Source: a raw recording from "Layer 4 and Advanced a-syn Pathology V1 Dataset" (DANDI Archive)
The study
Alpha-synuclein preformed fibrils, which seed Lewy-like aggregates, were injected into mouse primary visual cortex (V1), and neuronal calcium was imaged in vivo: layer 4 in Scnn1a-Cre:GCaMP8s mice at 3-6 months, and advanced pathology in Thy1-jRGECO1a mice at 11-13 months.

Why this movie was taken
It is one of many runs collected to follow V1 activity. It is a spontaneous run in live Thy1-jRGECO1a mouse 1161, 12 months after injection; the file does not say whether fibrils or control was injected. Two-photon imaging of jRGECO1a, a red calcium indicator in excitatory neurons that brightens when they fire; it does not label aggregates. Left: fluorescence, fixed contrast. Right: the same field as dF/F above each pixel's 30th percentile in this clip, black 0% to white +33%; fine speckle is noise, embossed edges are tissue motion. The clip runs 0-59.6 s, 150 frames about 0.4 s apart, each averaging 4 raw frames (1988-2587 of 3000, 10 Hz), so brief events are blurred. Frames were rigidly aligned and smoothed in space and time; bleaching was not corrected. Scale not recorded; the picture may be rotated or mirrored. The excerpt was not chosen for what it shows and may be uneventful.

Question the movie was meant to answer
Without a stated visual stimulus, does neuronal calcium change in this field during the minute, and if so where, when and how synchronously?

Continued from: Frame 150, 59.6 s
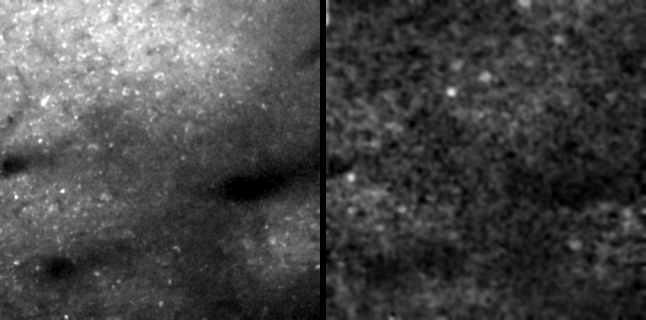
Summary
Excitatory V1 neurons, driven by recurrent and thalamic input, fire spikes that admit calcium; jRGECO1a brightens, then fades with a half-decay of 0.11-0.18 s in this type of mouse [PMC6181368], so signals held for a second or more mean continued firing. Here, with no stated stimulus, activity had two parts. Single neurons fired brief, staggered bursts that moved between small groups. Three widely separated neurons became active nearly together at 18.4-19.2 s, then recovered separately by 21.6 s. One neuron at the edge of the lower-right patch burst strongly twice, at 30.8-32.0 s and 40.0-42.4 s. A cluster between the left-hand vessel shadows was recruited at 41.2-42.0 s, and neurons around the upper-left shadow at 48.4-50.0 s; in both, cells started and stopped at different times, which suggests shared local input with separately ending bursts. Two neighbours and a distant cell coincided at 56.0-56.4 s. Beneath this, a diffuse neuropil signal rose and fell across the whole field, most deeply at 30.0 s and most strongly at 31.2, 42.0 and 56.4 s. Tissue texture stayed nearly constant through these swings, so they are probably shared dendritic and axonal activity, not mainly axial brain movement.

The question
Yes, with limits. Neuronal calcium changes throughout the minute without a stated stimulus. Compact rises in cell-sized spots, some matching bodies in the raw tissue, appear in the upper neuropil, around the upper-left shadow, between the left-hand shadows, above the large shadow and in the lower-right patch. The clearest is the edge neuron, still bright at 41.2 s while its surroundings are dark. Firing of somata is mostly staggered; near-coincidence appears at 18.8-19.2, 41.6-42.0 and 56.0-56.4 s. The neuropil is far more synchronous: it swings by about 12% either side of baseline, and regions across the field correlate at 0.91 on average. As it swings, inert puncta hardly change and the fine pattern correlates as well between low and high frames as within them, whereas a real softening of the tissue at 17.2-17.6 s is readily detected. Cells and neuropil are linked: compact events are about four times commoner in the brightest third of frames than in the dimmest. Without a second fluorophore, some movement cannot be excluded, and 0.4 s averaging and smoothing hide weak events and fine timing.

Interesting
1. The edge neuron burst twice from the same site, holding its calcium high for over 2 s the second time, and was weakly active at 12.4, 36.4 and 50.8 s. Prolonged firing is more likely than slow indicator decay. Elsewhere, fibril-seeded somatosensory neurons were hyperactive in awake mice without altered transient kinetics [PMC8643497], but this mouse's treatment is unknown. I am fairly sure of the duration, not of the cause. Targeted electrical recording with imaging, then aggregate staining of the same cell, would test it.

2. Two neighbours above the large vessel shadow and a central upper cell were active together at 10.0-10.4, 15.2-15.6 and 33.2-33.6 s. One neighbour correlates with both others (0.51 and 0.62) beyond any time-shifted control, so they may form a local ensemble. My confidence is moderate, since each member also fired alone or with other partners. Pairwise correlations over the full recording and holographic stimulation of single members would test it.

3. The neuropil swung by over 20% within 1.2 s (30.0-31.2 s) and sometimes fell later around a local burst (50.4 s). In mouse V1, neuropil activity is coherent over at least 200 micrometres, more so under light anaesthesia than in quiet wakefulness [PMC5519560], so these swings may report brain state. An activity-independent fluorophore, field-potential recording and pupil tracking would test this.

